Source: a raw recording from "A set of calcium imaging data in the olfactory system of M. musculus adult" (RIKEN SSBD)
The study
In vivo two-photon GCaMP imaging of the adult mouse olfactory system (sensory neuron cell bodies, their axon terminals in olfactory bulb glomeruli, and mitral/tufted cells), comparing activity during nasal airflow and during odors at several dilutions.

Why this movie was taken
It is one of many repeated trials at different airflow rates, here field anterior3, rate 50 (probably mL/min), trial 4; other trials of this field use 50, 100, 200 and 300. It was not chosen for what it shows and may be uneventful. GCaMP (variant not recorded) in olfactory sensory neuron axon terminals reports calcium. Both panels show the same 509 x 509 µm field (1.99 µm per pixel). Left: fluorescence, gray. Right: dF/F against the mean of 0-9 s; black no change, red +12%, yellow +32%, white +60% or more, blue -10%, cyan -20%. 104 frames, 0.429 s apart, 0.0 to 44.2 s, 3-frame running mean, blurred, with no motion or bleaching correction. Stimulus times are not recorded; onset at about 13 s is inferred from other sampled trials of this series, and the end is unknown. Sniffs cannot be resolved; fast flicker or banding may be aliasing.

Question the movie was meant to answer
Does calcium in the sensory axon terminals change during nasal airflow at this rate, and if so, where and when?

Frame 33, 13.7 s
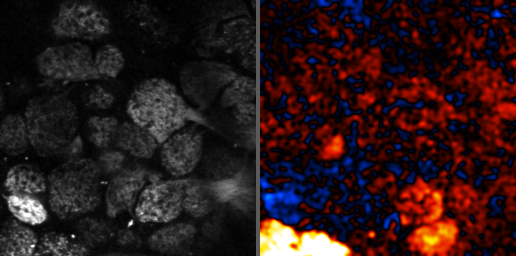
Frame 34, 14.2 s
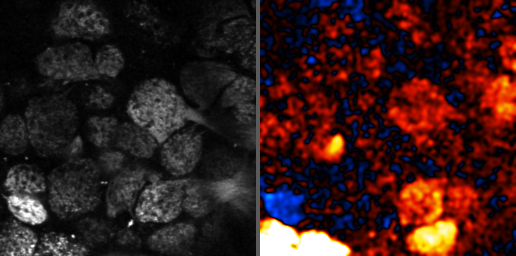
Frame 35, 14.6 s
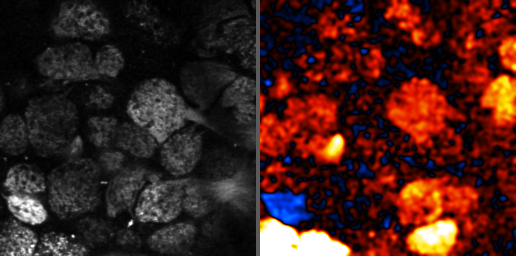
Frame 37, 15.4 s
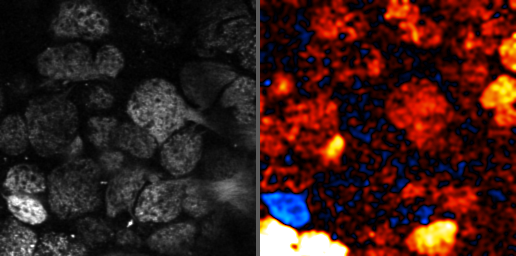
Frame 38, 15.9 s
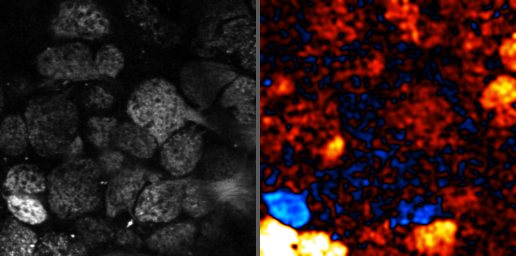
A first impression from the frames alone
A sub-region stays raised about 20 s after the inferred offset, with a late partial regrowth. Frames: this part rises with the others, is about 10% up near 24.9 s, regrows to 12-15% by 27.9-33.9 s, and is still about 7% up at 44.2 s. The rest of that glomerulus returns to near baseline. Notes: the late rise recurs in repeat trials. Indicator decay alone should not regrow. Inference: a separate receptor channel with a prolonged or rebound discharge, an odorant-like ligand held in mucus, or a calcium-activated afterdischarge. A diffuse rise in surrounding tissue may add to it.

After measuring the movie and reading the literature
One smell-map patch stays bright after airflow
After air flows through a mouse's nose, one sharply bounded patch of smell-nerve endings stays brighter than before until the recording ends, about 20 seconds after the inferred end of airflow, in all six recordings of this one field, while the patch touching it returns to about baseline or below; a partial regrowth at low airflow is less certain.

What is missing comes first. There is no no-airflow trial, flow command, breathing trace or cell-body recording, so the cause is untested. The late regrowth, tested against 217 shifted masks for departure from monotone decay, exceeds their 95th percentile in only 1 of 6 movies.

The persistent signal is much firmer. In this field many sensory axon glomeruli brighten during nasal airflow, and most then fade. At the right edge one compartment does not. In the main movie it rises to 20% with its neighbours, sags to about 8.5% by 21-26 s, reaches 13% at 30-34 s and is still 8% up at 39-45 s; the touching lower part stays near baseline. With the region drawn only from the other five movies, its 28-40 s level is 11.9, 7.6 and 11.5% at rate 50, 13.3% at 100, 16.6% at 200 and 24.4% at 300: 6 of 6 movies, each above every control mask. Subtracting the surrounding ring does not remove it. The edge is 8-18 µm wide in 6 of 6 movies, close to the display blur, and lies at an anatomical notch without a clear dark gap.

At rate 300 the lower part drops from 47 to 3% in about two seconds from 23.6 s. This gives an inferred airflow end and shows that the indicator can fall fast next door. The tail is larger at higher rates, though with one trial each above 50.

The regrowth is visible between fixed windows after ring subtraction in the three rate-50 trials and the rate-100 trial (2.5-4.0%), small at 300 and absent at 200. At rate 50 it begins before the inferred offset, and at 100 after it. Part of the raw rise is recovery from general darkening. "Rebound" is a description of shape at most.

I infer a separate glomerulus, or a separately innervated part, with prolonged axonal calcium drive. Slow local clearance remains a serious rival, because the late level is roughly a fixed share of the airflow response. Running means and blur cannot create the tail; a single plane could cut two overlapping glomeruli.

The nearest work opened reports airflow responses at sensory axons that differ by glomerulus (PMC13116878). Sharp microdomains are known (PMC6265328), as is post-odor persistence in mitral/tufted dendrites (PMC13066794); mean receptor axon decay is about 4.7 s (PMC6045664). What is left as new is one compartment's tail after airflow, in one field and presumably one animal. The likely source paper could not be opened and may show it.

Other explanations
1. Slow calcium clearance or indicator buffering peculiar to this compartment, without firing: about 20%. For: the late level is a fairly constant share of the airflow response (about 0.35-0.57 of peak at 50 and 100; about 0.5 of the 19-23 s level at 200 and 300), and decay is nearly monotone at 200 and 300. Against: the regrowth at 50 and 100, if real, and the 27-35 s plateau followed by a further fall at 300.
2. Presynaptic modulation in the bulb, or a breathing change after airflow, acting on one glomerulus: about 10%, untested.
3. Surrounding drift or haemodynamics: about 5% for the tail, since ring subtraction leaves it in 6 of 6; likely contributor to regrowth, as the nerve layer darkens to about -6% and recovers in 100_3 and subtraction removes the rise in 200_4.
4. Motion or focus: about 3%. Against: small shifts, fixed edge in 6 of 6, neighbour spared. For: some texture loss.
5. Spontaneous fluctuation: about 2%. Against: 6 of 6 with flat baseline.

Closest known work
NEAREST: PMC13116878 (opened): summarises airflow responses at OSN axons in about 50% of glomeruli, amplitude varying by glomerulus. Same: airflow, OSN input, glomerulus-specific. Differs, and what is left as new: a tail to the end of recording in one compartment with its touching neighbour at baseline; the passages read give no tail or late regrowth.
PMC6265328 (opened): sharply bounded functional microdomains within single glomeruli from co-innervation; 4.8% of glomeruli in OMP+/- and in OMP+/+ GCaMP3 mice, 24.7% in OMP-/-. Same: sub-region with its own response. Differs: defined by odor tuning.
PMC13066794 (opened): OFF responses that persist long after odor in mouse mitral/tufted dendrites; states that sensory neuron activity largely ceases after odor offset. Same: post-stimulus persistence. Differs: postsynaptic, odor.
PMC6045664 (opened): GCaMP3 in receptor neuron axons; odor-response decay constant 4.74 s in wild type, 4.51 s without Ano2. Differs: far shorter mean decay; gives no support to a calcium-activated chloride afterdischarge.
PMC7073388 (opened): homologous TAAR glomeruli have similar decay times. Related only.
PMC6768483, PMC4585128 and PMC9352350 (opened): no matching result in the passages read.

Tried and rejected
Ring and neighbour subtraction as a way to remove the tail (it stays). A mask biased by the tested movie (leave-one-out masks give the same levels). Motion and focus. Regrowth as unique in the field: rejected; the lower-left glomerulus recovering from suppression rises more, and control masks match or exceed the monotone-departure in every movie. Slow decay as unique: rejected; the bottom-left corner glomerulus also decays slowly (50.9, 33.5, 20.2, 4.5% at 300), but nearly to baseline by 39-45 s. Off-rebound at a fixed delay: rejected (troughs at 19.7-27.9 s). My first draft treated departure from monotone decay against baseline noise as sufficient; the control masks show that was too generous.
PROCESSING: the movies are single-plane, 3-frame running means with blur, display-compressed, and dF/F lacks offset subtraction. Averaging 1.3 s cannot make a 20 s tail, and blur softens rather than creates an edge. Offset and colour decoding make percentages approximate; the grey panel gives the same course at larger amplitude. A single plane could cut two overlapping glomeruli.

